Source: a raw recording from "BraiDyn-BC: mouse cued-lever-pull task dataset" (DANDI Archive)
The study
Wide-field calcium imaging of the dorsal cortex was combined with behavioural measurements while water-restricted, head-fixed mice learned over 15 sessions to pull a lever with the right forelimb within 1 s of a tone and hold it for water.

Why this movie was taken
It is one of many recordings in a collection made to link cortex-wide activity to movement and learning; nobody chose it for what it shows. Awake male VGluT1-Cre::Ai162 mouse VG1-GC#63, 194 days old, training day 15 of 15. GCaMP6s in excitatory neurons reports population calcium, not single cells, through intact skull. Olfactory bulbs top, visual cortex bottom, left hemisphere left. Left panel: blue-excited fluorescence, fixed contrast. Right panel: blue minus violet dF/F (brighter = more active), against each pixel's 25th percentile in the clip, -4.1% (black) to +24.4% (white); some blood-flow signal may remain on vessels. Clip 0-59.4 s, 199 frames about 0.3 s apart, each averaging 9 raw frames, so faster changes are blurred. Tones (0.2 s), each followed by a successful pull: 3.9, 10.7, 29.8, 36.3, 42.5, 49.1 s; water: 4.5, 11.2, 30.4, 36.8, 43.0, 49.7 s. Levers were also pulled without a tone, e.g. 18.2-19.4, 22.9-23.1, 26.0, 56.0-56.5 s. Licks: 0.1, 4.1-6.7, 10.9-13.0, 18.3-19.3, 30.2-32.2, 36.5-38.5, 42.7-44.5, 49.6-51.7 s. Spatial scale not recorded.

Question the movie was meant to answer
Does cortical activity change around tones, pulls, licks and water, or at other times, and if so where and when?

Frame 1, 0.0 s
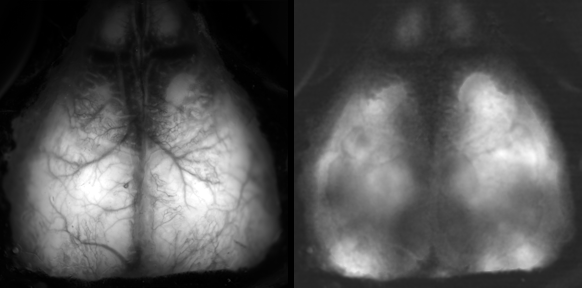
The dorsal cortex of this awake mouse is already active before the first tone of the clip. GCaMP6s in the excitatory neurons brightens as calcium enters spiking cells, and each pixel pools many cell bodies, dendrites and axons. From front to back lie the olfactory bulbs, the frontal motor areas, the somatosensory body map with whisker cortex at its side, the retrosplenial cortex along the midline, and the visual areas. These regions exchange signals through long-range, callosal and thalamic connections. In a trained mouse, a tone should recruit circuits for the right forelimb pull, mainly in the left hemisphere, then for licking and reward; the experiment asks where and when.

Now, frontal motor and anterior somatosensory cortex are raised on both sides, more strongly on the right, where a bright lateral band probably covers forelimb or mouth cortex. Posterior visual cortex is also high bilaterally, while retrosplenial and midline cortex stay near baseline and the more lateral parietal cortex, likely whisker territory, is intermediate. A lever pull is logged at 0.0-0.2 s and a lick at 0.1 s, so forelimb and orofacial movement or arousal probably contribute, though GCaMP6s decays slowly and the activity may have begun before the clip. The stronger right side is not what a right-forelimb command alone would predict, but left frontal cortex is dimmer at rest, so unequal optics or expression, as well as residual blood-flow signal, could add to it.

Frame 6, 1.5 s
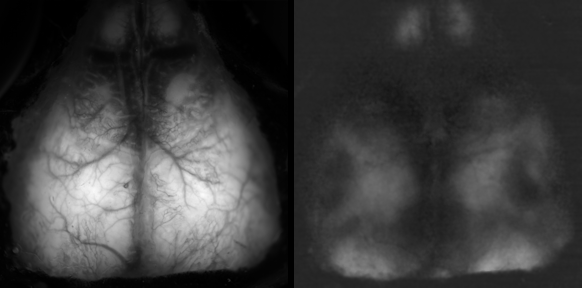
The cortex is leaving its active state, and frontal and lateral circuits quiet most. Calcium in frontal motor and anterior somatosensory cortex stays high until about 0.6 s, although the bright right lateral band is already fading, then falls steeply, reaching near baseline by 1.5 s and taking most of the left-right asymmetry with it. Spiking probably dropped across these areas at nearly the same time, since GCaMP6s itself takes several hundred milliseconds to decay. The logged lever pull ended at 0.2 s and no lick follows the one at 0.1 s, so this fits the end of a forelimb, orofacial or postural movement, though a fall in arousal could do the same.

The decline is uneven: medial parietal cortex, probably hindlimb and trunk territory, and posterior visual cortex keep moderate activity, while the whisker region is low. The olfactory bulbs instead rise by 0.6 s and stay raised, perhaps driven by sniffing, so the cortical fall is not a global loss of signal. Residual blood-flow signal could exaggerate the frontal drop.

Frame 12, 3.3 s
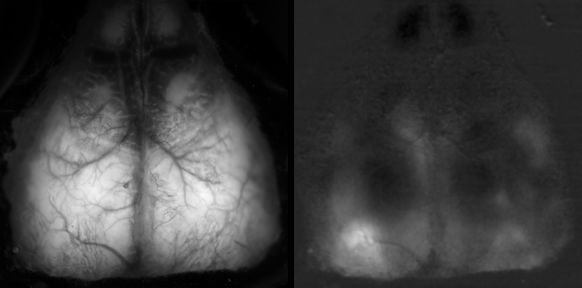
The cortex finishes quieting, then switches to a different pattern, led by left visual cortex. Until 2.4 s calcium keeps draining from medial parietal and posterior visual areas, with the right parietal patch outlasting the left. Between 2.4 and 2.7 s a focus ignites in left visual cortex, peaks near 3.0 s and is only slightly dimmer at 3.3 s, extending forward along the lateral parietal margin. By 3.0 s midline retrosplenial and medial frontal cortex, especially on the left, have risen too, with a weaker focus in right visual cortex, while medial parietal cortex falls further.

Visual cortex is known to be wired to retrosplenial and medial frontal areas, so this is probably one network becoming active together. The tone comes only at 3.9 s and no lick or pull is logged, so a right-field visual input, an eye movement or spontaneous activity could be the trigger. The olfactory bulbs fall below baseline, perhaps as sniffing stops. Sharp vessel edges suggest slight brain movement, too fine to explain the broad visual focus.

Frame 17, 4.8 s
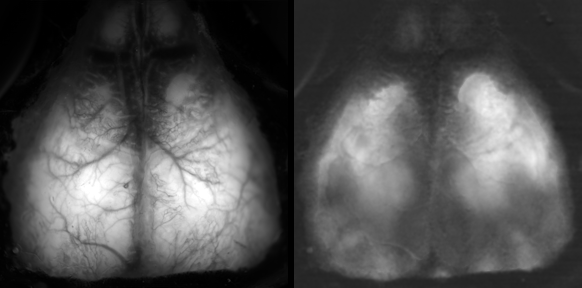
The trained cue-pull-lick sequence now recruits sensorimotor cortex in both hemispheres. Before it, the left visual focus fades and a band across parietal and whisker cortex sinks to its lowest by 3.9 s, around tone onset, perhaps because the mouse is holding still. By 4.2 s calcium jumps together in frontal motor, anterolateral somatosensory and medial parietal cortex, the last probably hindlimb and trunk territory; medial parietal cortex only looks late because it starts from a deeper trough. All strengthen by 4.8 s, to about 13-21%. Whisker cortex reaches only 5-8% and retrosplenial cortex stays low, so this is not uniform arousal.

Pulling and licking both start at 4.1 s, before water at 4.5 s, so the first rise cannot be a response to water; tone, pull and licking overlap too closely to separate. The response is again stronger on the right and resembles the opening pattern, which also accompanied a pull and a lick. Its bilateral spread favours a shared orofacial or postural drive in addition to a right-forelimb command; the side difference is weaker evidence, because left frontal cortex is dimmer at rest. The brief brightening of midline vessels at 4.2 s is probably movement or blood flow.

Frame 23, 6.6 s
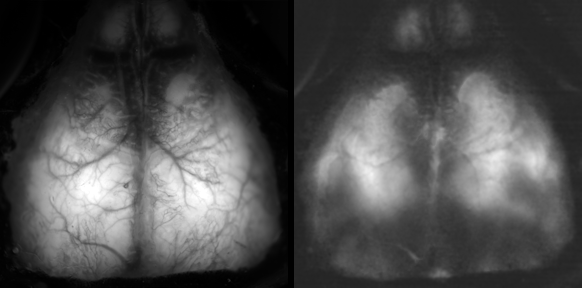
The cortex passes from a frontal peak to a phase weighted toward body-map somatosensory cortex while the mouse keeps licking and holding the lever. Calcium in frontal motor and anterolateral cortex, probably mouth and forelimb territory, peaks at 5.1 s, about 0.6 s after water and strongest on the right. It then eases until 6.0 s without returning to baseline. Licks continue to 6.7 s and the lever stays pulled to 6.8 s, so the frontal peak simply follows neither; starting the lick bout, the pull, or reward arrival may recruit extra spiking, blurred by GCaMP6s decay. The load sensor reads twice its session average from 4 to 6 s, so whole-body movement is part of this state.

By 6.3-6.6 s central somatosensory cortex, probably limb and trunk territory, brightens again in both hemispheres, and on the right activity extends back behind whisker cortex. This later timing suggests fresh input, perhaps from a postural or paw movement. Visual cortex declines, while the olfactory bulbs climb from 4.8 s to 5.7 s, possibly with renewed sniffing. The midline streak flickers along the sagittal sinus, so it is more likely blood or movement than retrosplenial activity.

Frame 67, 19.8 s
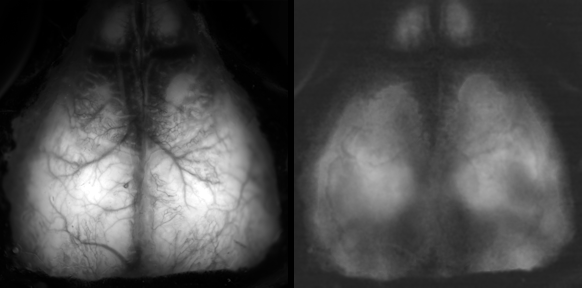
The cortex repeats its movement-related pattern without a tone or water, so neither is needed to evoke it. It first quiets by 8.1 s; medial frontal and lateral parietal foci flicker at 9.0-9.3 s and left visual cortex flares at 9.9 s, again before a tone. In the second cued trial calcium climbs from 10.8 s, ahead of water at 11.2 s; frontal cortex peaks at 11.7 s and right body-map cortex at 12.6-13.2 s. It drains by about 14.4 s although the lever stays pulled to 15.4 s, so holding it does not sustain the response.

At 15.3-15.9 s, between that release and a brief pull at 15.9 s, a different set activates: lateral parietal (probably whisker) cortex, especially on the right, medial frontal cortex and the olfactory bulbs, while body movement stays low. In rodents, whisking and sniffing are coupled (PMC6003246), so this is probably a whisk-sniff bout, though neither was measured. Activity then shifts toward right somatosensory cortex by 16.2 s and falls near baseline by 18.0 s.

During the uncued pull and licking from about 18.2 s, the task-like pattern returns by 18.6-18.9 s, with whisker cortex weaker. By 19.8 s frontal activity eases, medial parietal activity persists, and the bulbs have risen.

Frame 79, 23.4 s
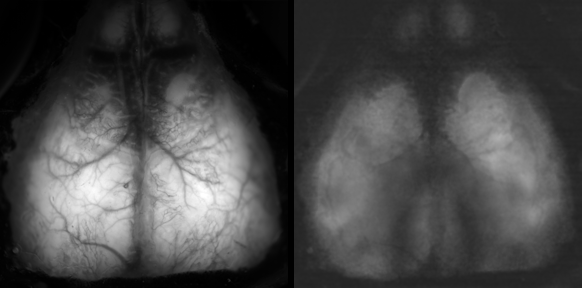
The cortex falls silent after the uncued pull-and-lick episode, then a second uncued pull is preceded by a different sequence. Frontal and lateral calcium collapses by 20.4 s and drops below baseline at 21.0 s, while medial parietal cortex, probably hindlimb and trunk territory, drains last. The undershoot may reflect reduced spiking as the mouse becomes still, or residual blood-volume signal after strong activity. The olfactory bulbs outlast the frontal fall, then dip.

A small right lateral parietal focus appears at 21.9-22.2 s. At 22.5 s it jumps to about 10%, joined by paired medial frontal foci, with retrosplenial cortex following at 22.8 s as medial parietal cortex dips. Even allowing for frame averaging, this precedes the pull logged at 22.9 s, so it is not a response to it; preparation, whisking or an undetected early movement is plausible. By 23.4 s frontal motor and anterolateral cortex are active bilaterally, but at roughly half the strength of the cued trials, with the strongest part over right forelimb cortex.

No licks are logged here, so licking is not required for this frontal response, and the lower medial parietal signal, about 6%, distinguishes it from the lick-associated episodes.

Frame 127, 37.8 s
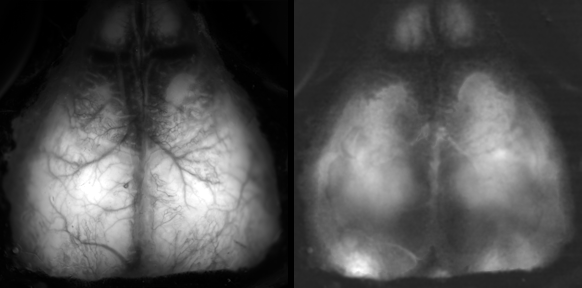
The cortex passes through another uncued pull and one rewarded trial, falls into a deep quiet state, then rebuilds almost the same sensorimotor pattern on the next trial. Around the 26.0 s pull, with no licks, lateral parietal (probably whisker) cortex, mainly right, and medial frontal cortex lead from 25.5-25.8 s, joined by retrosplenial cortex, while medial parietal cortex is still in a trough; all fade by 27.0 s. Medial frontal and retrosplenial cortex stir again at 28.5-29.4 s, before the tone.

Sensorimotor calcium rises by 30.3 s, and right visual cortex peaks at 30.6 s. Near 32 s, as licking ends, lateral foci, probably mouth cortex, are brightest, more on the right. Frontal activity drains first, while medial parietal cortex outlasts it through 33.6 s.

By 35.4 s nearly all cortex and the bulbs are below baseline, with almost no body movement, though residual blood-volume signal could deepen the trough. A weak right visual focus appears at 36.0 s, before the 36.3 s tone, so the tone probably did not trigger it. By 36.9 s sensorimotor cortex is active again; right visual cortex peaks at 37.2-37.5 s and left at 37.8 s. Midline vessels brighten at 31.2 and 37.8 s, about 1.5 s after each tone, favouring a delayed blood-flow response.

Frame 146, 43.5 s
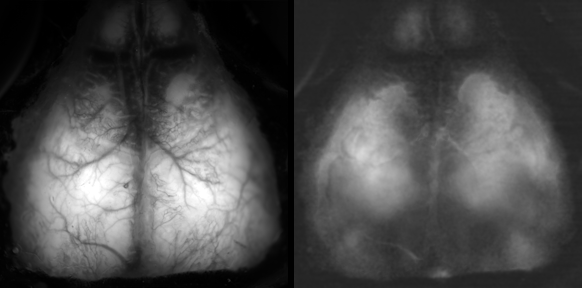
The cortex ends one rewarded trial, surges once more on its own, goes quiet, then stirs in retrosplenial cortex before the next tone. By 38.7 s, just after licking stops, left visual activity has faded, while left medial parietal (probably limb or trunk) and right lateral cortex peak. Frontal areas then drain, but at 39.9-40.2 s somatosensory cortex rebounds and right visual and posterolateral cortex rise to about 18%, far above the left, with no lever or lick logged. By 41.7 s nearly everything is silent, with left posterior cortex below baseline.

At 42.0-42.3 s, before the 42.5 s tone, paired retrosplenial lobes and a midline band reaching forward rise, and they persist at 42.6 s while sensorimotor cortex stays low. The tone therefore did not start this activity. Its broad, symmetric shape suggests neural activity, perhaps alerting, anticipation or a spontaneous event.

By 43.5 s, with pull, licking and water, frontal and somatosensory cortex are active bilaterally. The left somatosensory focus is now stronger, allowing a right-forelimb contribution. Visual cortex stays weak, so strong visual activation is not required. Midline vessels begin to brighten within 1.0 s of this tone, so movement may add to a delayed blood-flow response.

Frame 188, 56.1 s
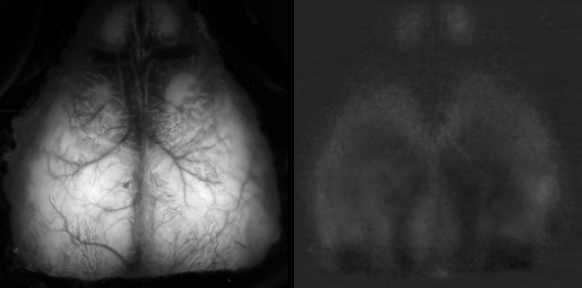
The cortex completes its last two cued trials, each followed by quiet, then begins to stir around an uncued pull. In the first, frontal activity eases while medial parietal and right mouth cortex peak at 44.4-44.7 s, near the end of licking; all are quiet by 46.5 s. At 48.3-48.9 s lateral, visual and retrosplenial cortex rise modestly with no event logged, before the 49.1 s tone. Sensorimotor calcium is climbing at 49.5 s, slightly before water at 49.7 s, so reward cannot have started it. Frontal motor and right lateral cortex peak at 50.1 s and left medial parietal cortex, probably limb or trunk territory, at 51.0 s, repeating the frontal-then-body-map order. Midline vessels are clearest at 43.8-44.1 and 50.7 s, 1.3-1.6 s after the tones, supporting delayed blood flow.

After licks end at 51.7 s, calcium falls near baseline by 53.4 s, although the lever stays pulled to 54.1 s. Paired posterior lateral foci and retrosplenial cortex outlast it at 53.7 s, and by 54.6 s frontal and somatosensory areas are below baseline while retrosplenial cortex stays relatively high. Residual blood-volume signal could deepen this trough.

At 56.1 s, beside the 56.0 s pull, medial frontal, retrosplenial and right lateral cortex rise weakly, resembling the pattern before the 22.9 s pull.

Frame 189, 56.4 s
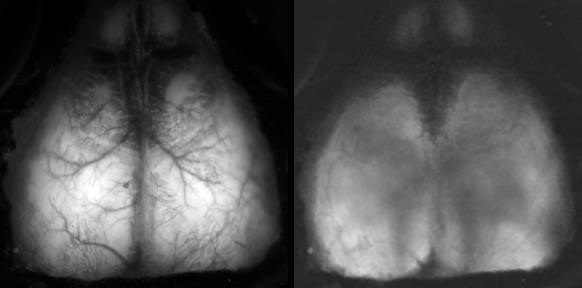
Nearly the whole dorsal cortex ignites within one 0.3 s frame, and the visual areas lead. Visual cortex, among the lowest regions at 56.1 s, is now the brightest on both sides, most strongly in left posterolateral cortex. Retrosplenial cortex, especially on the left, medial frontal cortex and the lateral margins rise with it. Left anterior somatosensory cortex, probably including forelimb territory, and medial parietal cortex rise less, so the uncued pull (56.0-56.5 s) is not matched by a dominant left forelimb response.

The visual, retrosplenial and medial frontal set recalls the 3.0 s event, but is much broader. With no tone or lick logged, a sudden arousal shift out of the quiet state, possibly with an eye or body movement or a visual input, could drive it. Blood flow is probably too slow for this jump, and the bulbs barely change, which argues against a uniform illumination change. Faint vessel edges allow slight brain movement, but not the broad regional pattern.

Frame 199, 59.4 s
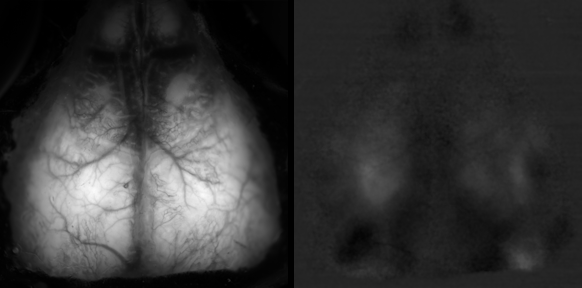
The cortex-wide ignition concentrates in whisker-related cortex, left before right, then shuts off within about 1.5 s. By 56.7-57.0 s left lateral parietal cortex, probably whisker territory, and by 57.0 s posterior left visual cortex exceed the display range; a right lateral focus and both frontal areas are strongly active, while retrosplenial cortex has already peaked and is declining. The olfactory bulbs have now joined modestly, so their weak signal at 56.4 s reflected a later rise. Whisker and bulb activity together suggest a whisk-sniff bout within an arousal shift, though neither was measured; the load sensor does report above-average body movement across 56-58 s. The left peak lies behind likely forelimb cortex, so the pull alone explains it poorly.

Calcium eases at 57.3 s, yet right whisker cortex peaks only at 57.3-57.6 s, as the left side falls. Frontal areas have mostly drained by 57.9 s, while medial somatosensory, right lateral and posterior visual cortex outlast them. By 58.8 s retrosplenial and left visual cortex are deeply below baseline, unlike the 54.6 s trough, where retrosplenial cortex stayed high. Spiking has probably dropped, though residual blood-volume signal may deepen this. At 59.4 s left medial parietal cortex and a small right visual focus rise modestly, without logged behaviour.

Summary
The dorsal cortex of this trained mouse alternates between quiet and brief, widespread active states. Excitatory neurons in frontal motor and somatosensory cortex probably share long-range, callosal and thalamic drive, so both hemispheres rise together. A high-calcium sensorimotor episode accompanies each of the six cued trials (about 4.2-7.8, 11.1-14.4, 30.3-33.6, 36.6-40.8, 42.9-45.9 and 49.5-53.1 s). In most of these frontal motor cortex peaks first and medial parietal cortex, probably limb and trunk territory, later. Similar but shorter activity accompanies uncued pulls near 18.6-20.4, 23.4, 26 and 56.4 s.

Other networks act separately. Left visual cortex leads events at 3.0 and 9.9 s, right visual cortex at 40.2 s; whisker-related cortex and the olfactory bulbs are active at 15.6 s, and retrosplenial cortex rises at 42.0 s, before a tone. Calcium is very low at 21.0, 27.3, 35.4 and 54.6 s. From the last trough, visual cortex leads a cortex-wide ignition at 56.4 s, largely over by 58.2 s.

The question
Partly. Bilateral frontal motor and somatosensory calcium rises around every tone-pull-lick sequence (4.8, 43.5 s). Water does not start it, because the rise precedes water at 4.2, 10.8 and 49.5 s. A tone is not required (19.8, 23.4 s), and neither is licking (23.4 s). Frontal and somatosensory calcium follow the load sensor closely (correlation about 0.8-0.9 over 2 s bins), visual and retrosplenial calcium less (about 0.4-0.5), so body movement is a leading explanation; movement-related activity across the whole dorsal cortex is known in another task (PMC8324299). Cued episodes last about 3-4 s, the uncued pull with licks 1.8 s, and pulls without licks 0.6-1.5 s. Licking, reward, lever holding and body movement all last longer in cued trials, so which prolongs activity is unresolved, though calcium drained by 14.4 s with the lever still pulled. Before the 22.9 and 26.0 s pulls, lateral parietal and medial frontal cortex rise first. Activity also changes without logged lever or lick events (3.0, 40.2, 42.0 s). Tone, pull and lick effects remain inseparable: every tone led to a pull, and 0.3 s averaging plus GCaMP6s decay blur their order. Learning cannot be judged from one session.

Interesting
1. Right-hemisphere cortex is often the more active side (0.0, 4.8, 23.4 s), although the right forelimb pulls; 43.5 s favours left somatosensory cortex. This mouse shows the same frontal right bias in clips from training days 3 and 8, and its left frontal cortex is dimmer at rest each time, while a mouse with even brightness shows no such bias. Unequal expression, optics or dim-pixel damping is therefore at least as likely as asymmetric licking or posture. Correcting for resting brightness, tracking the face and paws, and training the left forelimb would test it.

2. Visual, retrosplenial and medial frontal cortex activate together at 3.0 s and, far more broadly, at 56.4 s. Gratings activate these three areas in mice (PMC4458613), so they may form a network engaged by eye movements, visual input or arousal. I am moderately confident in the grouping and unsure of the trigger: body movement was low at 3.0 s but raised at 56-58 s. The long plateau and strong visual part make the brief epileptiform events known in some GCaMP6 lines (PMC5604087) unlikely. Pupil and eye tracking, darkness, and recordings over many sessions would test it.

3. Regions shut down unevenly: retrosplenial cortex stays high in the 54.6 s trough but is deeply low at 58.8 s. Quiet states may therefore differ. Baseline is a 25th percentile, so dips below it are expected, and blood volume may deepen them. My confidence is low; electrophysiology with independent haemodynamic imaging would test it.

